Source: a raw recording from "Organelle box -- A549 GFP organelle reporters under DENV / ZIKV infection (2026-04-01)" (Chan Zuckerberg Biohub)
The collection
Live A549 human lung adenocarcinoma cells, each well carrying one GFP-tagged organelle marker (SEC61B, TOMM20, EEA1 or CLTA), were imaged in 3D every 6 h on a spinning-disk confocal, in wells left uninfected or given Dengue or Zika virus. It pairs organelle reporters with label-free phase over an infection time course. For CLTA there are 17 uninfected, 18 Dengue and 17 Zika fields, two wells per condition.

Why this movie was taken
It is one uninfected control field (well D2), a baseline for the infected wells; it was not chosen for what it shows. Left panel: GFP-tagged CLTA, a marker for clathrin-coated vesicles, as a maximum projection that may not span the whole cell depth (gamma 0.7, fixed contrast; the brightest parts can saturate). Right panel: label-free phase of the same field, one plane. Four frames, at 0, 6, 12 and 18 h after the first; 0.352 µm per pixel. No virus was added here; filming began a few hours after virus was added to the infected wells. Cells can move, divide or detach unseen between frames. Bleaching, drift and focus are uncorrected. Fields of one well may overlap.

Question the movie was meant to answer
In uninfected cells, how are the CLTA signal, cell shape and cell coverage arranged, and do they change over 18 h?

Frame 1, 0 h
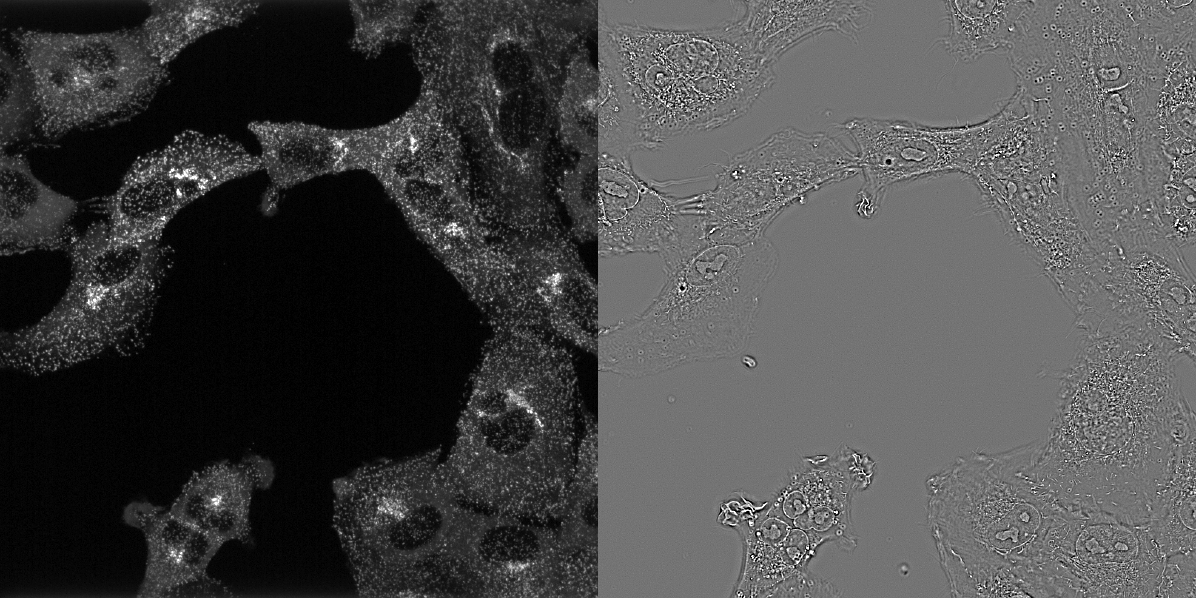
These A549 lung epithelial cells are running routine clathrin traffic with no virus present. Clathrin light chain A (CLTA) binds the heavy-chain triskelia that assemble into cages on membranes. In cells generally, coats at the plasma membrane bring in receptors and nutrients, while coats at the trans-Golgi network and endosomes sort cargo such as lysosomal enzymes; uncoating then returns triskelia to the cytosol. Dengue and Zika commonly enter by clathrin-mediated endocytosis, so this well shows how the machinery and cells look over 18 h without that challenge.

CLTA now occupies all three expected pools. Discrete puncta stud the spread cells out to their thin margins, as expected for surface pits and vesicles plus peripheral endosomes. A dense cluster sits beside most nuclei, probably trans-Golgi and nearby endosomes, and a haze marks unassembled or unresolved clathrin. Nuclei exclude the haze; puncta over them probably lie on membrane above or below, merged by projection.

The cells are subconfluent: a flat sheet borders a large open area, crossed by a chain of stretched cells joined at narrow contacts. Fine strands between neighbours are probably retraction fibres, suggesting recent movement. A compact group in the open area carries ruffled or blebbed protrusions, so attachment and motility already differ among uninfected cells.

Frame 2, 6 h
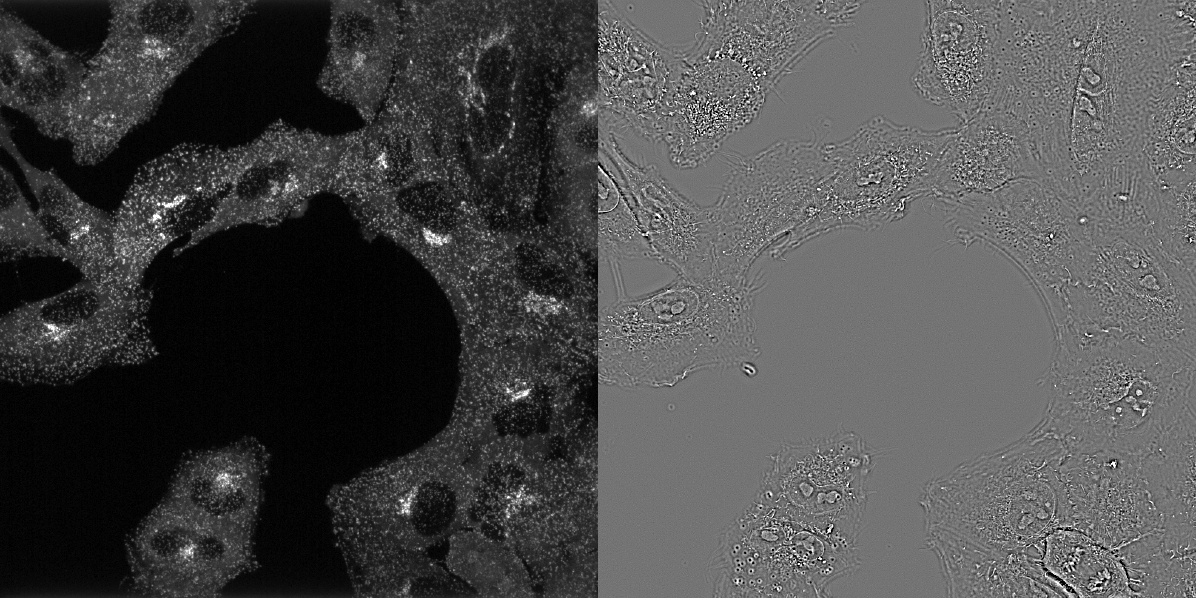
One uninfected cell is dividing while its neighbours remodel their edges and contacts. Low in the sheet, a thick, sharply outlined cell has no nuclear envelope; phase shows two parallel chromatin plates about 12 µm apart, so it is in anaphase. Its CLTA is reorganised too: no dense cluster remains, its haze is roughly twice that of flat neighbours and its puncta are about half as bright. In mammalian cells the Golgi disperses in mitosis (PMC8834581), and clathrin-mediated uptake stops early in mitosis and resumes in late anaphase (PMC3924242). Greater thickness probably adds to the haze.

In the bridging chain, the cell nearer the sheet has shifted toward its neighbour, and the narrow junction has become a broad contact, with a pointed process reaching alongside the neighbour's nucleus. That neighbour's dense CLTA cluster now lies on the opposite side of its nucleus, so nucleus and probable Golgi have repositioned relative to each other, perhaps as the cell changed polarity.

The sheet has advanced up to about 12 µm into the gap, and its angular border is now a smooth concave arc. Fibres along that edge suggest actomyosin tension between adhesions. Cells above the chain also extend into their own opening. The compact group has lost its ruffled or blebbed protrusions and spread. Elsewhere, puncta still reach the thin margins.

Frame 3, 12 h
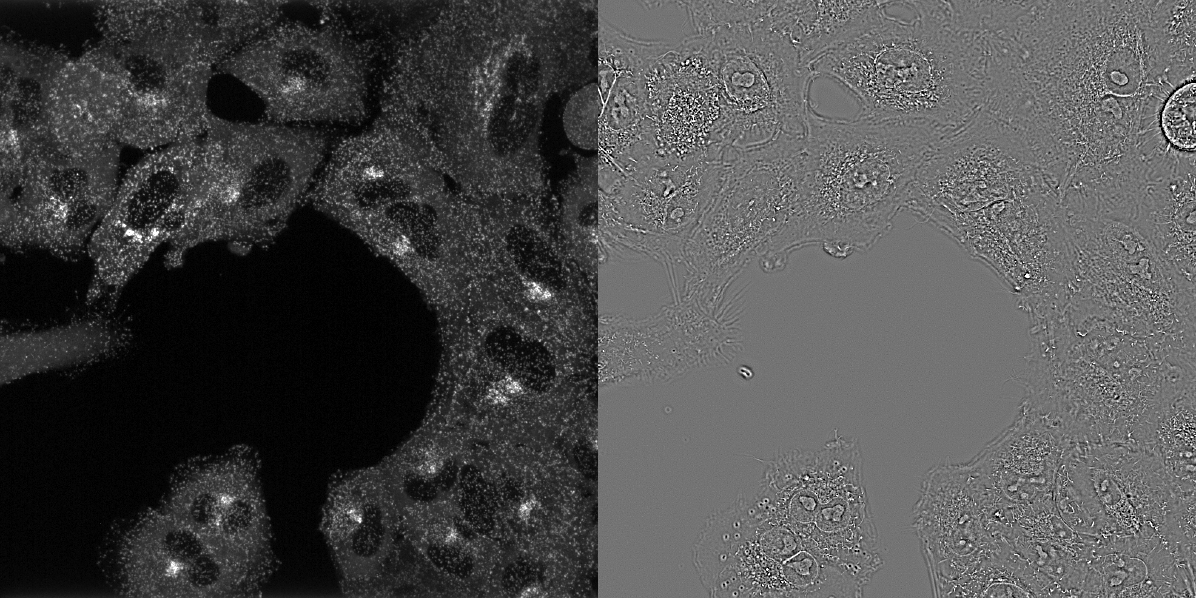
The uninfected cells are closing open space by moving, spreading and dividing while still redistributing clathrin. Cells above the bridging chain have met it, leaving small gaps, and the sheet has advanced by several micrometres. Below the chain, the adjoining cell has largely withdrawn from view. Its remaining arm ends in a fan of fine strands, probably retraction fibres, and contains mostly diffuse CLTA with faint puncta, perhaps because thicker cytoplasm adds out-of-focus haze.

In the chain's brightly punctate cell, the dense cluster now lies on the nucleus's gap-facing side, and in its chain neighbour the cluster has moved to the opposite side of the nucleus, so probable Golgi position remains changeable in both. Their edge carries blunt protrusions, one folded like a membrane ruffle and another more bleb-like.

The anaphase cell low in the sheet is gone, and more interphase nuclei occupy that area; this fits completed division and respreading, though which nuclei are the daughters cannot be told. A newly rounded cell at the field's margin has hazy CLTA, dim puncta and no bright cluster. Straight fibres radiate from it to the substrate. Mitotic rounding leaves such fibres, but interphase cells losing adhesion form them too (PMC10165398), and no chromosomes can be resolved in the part in view. Elsewhere, puncta and juxtanuclear clusters persist.

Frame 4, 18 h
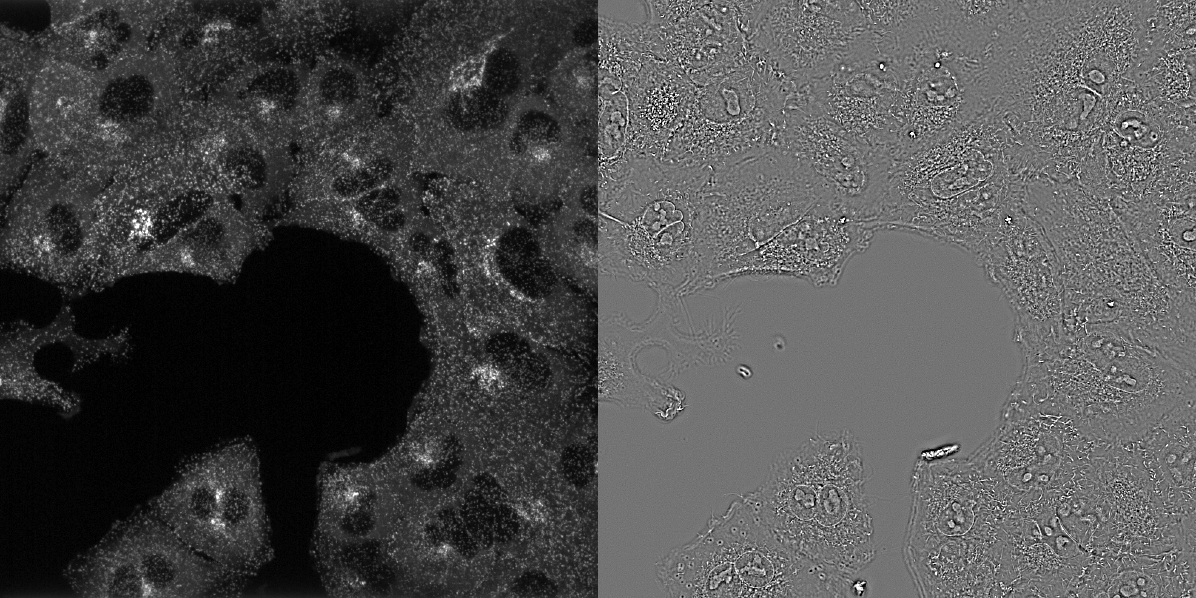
The uninfected cells have knit the upper sheet nearly closed, while the large gap below shrinks by only about 9%. The oval opening above the former chain has filled, and the chain's cells now form part of a broad front. A thick, granular cell with its own nucleus and CLTA cluster now lies sharply outlined against the brightly punctate cell, where no separate nucleus was distinct at 12 h; it may be a daughter cell or a neighbour that has moved in. The front's blunt protrusions are gone, leaving a mostly smooth concave margin along this cell, probably held taut by contractile actomyosin between adhesions.

The isolated arm has become a branched lamella with rounded concave edges and an enclosed opening, joined to the sheet by a narrow strand. Haze has fallen and discrete puncta stand out in its thin upper branches, supporting the idea that thick cytoplasm had obscured them; the lower limb, which ends in a ruffle, keeps its haze but has brighter puncta.

The brightly punctate cell's dense cluster now sits at one end of its nucleus, while a cell in the sheet beside the gap carries a curved CLTA band along its nucleus, probably trans-Golgi and nearby endosomes. The round cell at the field's margin is gone; spread cells nearby fit completed division, but detachment remains possible.

Over 18 h, coverage and cell shape changed, whereas the puncta, clusters and haze persisted.

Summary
These A549 cells move, spread and divide while clathrin keeps the same broad arrangement in interphase. Clathrin-coated membranes carry cargo inward from the surface and sort it at the trans-Golgi network and endosomes. CLTA puncta, juxtanuclear clusters and haze fit those sites plus unassembled or unresolved clathrin. At 0 h the cells formed a subconfluent sheet, a stretched chain and a compact group with blebbed or ruffled protrusions. By 6 h the chain's narrow contact had broadened, the sheet edge was a smooth arc and the group had spread; one cell in the sheet was in anaphase, with two chromatin plates, more haze, dimmer puncta and no dense cluster. By 12 h cells above had met the chain, while the cell below had largely withdrawn; interphase nuclei filled the dividing cell's place, and another cell had rounded. By 18 h the upper sheet was nearly closed, the rounded cell was gone and the withdrawn arm was a branched lamella. Clusters shifted around nuclei, but all three CLTA pools persisted. Movement, spreading and probably added daughter cells together explain the increased coverage.

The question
Largely answered for this field. All four frames show CLTA as puncta reaching thin margins, a dense cluster beside most nuclei and a diffuse haze excluded from nuclei. Detected puncta stayed near 23 per 100 µm² of cell, and typical in-cell signal was steady. The brightest signal fell by about 20%, as it also did in two other uninfected fields, so bleaching or flattening is likelier than a change in this field's trafficking. The layout was lost in the anaphase cell at 6 h and the rounded cell at 12 h. Shape and coverage did change: cells covered about 55, 63, 70 and 75% of the field in turn, the bridging chain became part of a nearly continuous upper sheet, and the lower group spread. The main gap shrank by roughly 28%, less than the upper openings, partly because the withdrawal seen at 12 h offset some gain. Six-hour intervals cannot show vesicle dynamics or follow a division from start to finish, projection cannot separate surface from internal puncta, and one field cannot define normal variation.

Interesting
1. The lower group appears to contain two binucleate cells. Phase shows paired nuclei from 0 h onward, each pair shares CLTA clustering, and a cleft separates the two cells by 18 h. This could reflect failed cytokinesis or fusion, with a shared Golgi and centrosome region. Fairly sure; close mononucleate neighbours remain possible. Test with membrane, DNA, Golgi and centrosome labels, and frequent imaging from before division.

2. The large cell in the upper part of the sheet carries CLTA as an extended perinuclear band rather than a compact cluster, looser at 12 h and more gathered at 18 h. In every frame phase shows two nuclear bodies separated by a sharp line, so its Golgi is probably stretched around a double or deeply cleft nucleus. The shape is clear; the band's identity is uncertain. Test by co-labelling TGN46, a cis-Golgi marker and EEA1, and measuring DNA content.

3. One chain cell keeps brighter puncta than most neighbours in every frame, typically 1.3 to 2.5 times as bright, suggesting lasting differences in reporter level, coat size or endosome load. Sure of the pattern, unsure of the cause. Test with total CLTA and heavy-chain staining, TIRF imaging of pit lifetimes and transferrin uptake in the same cells.

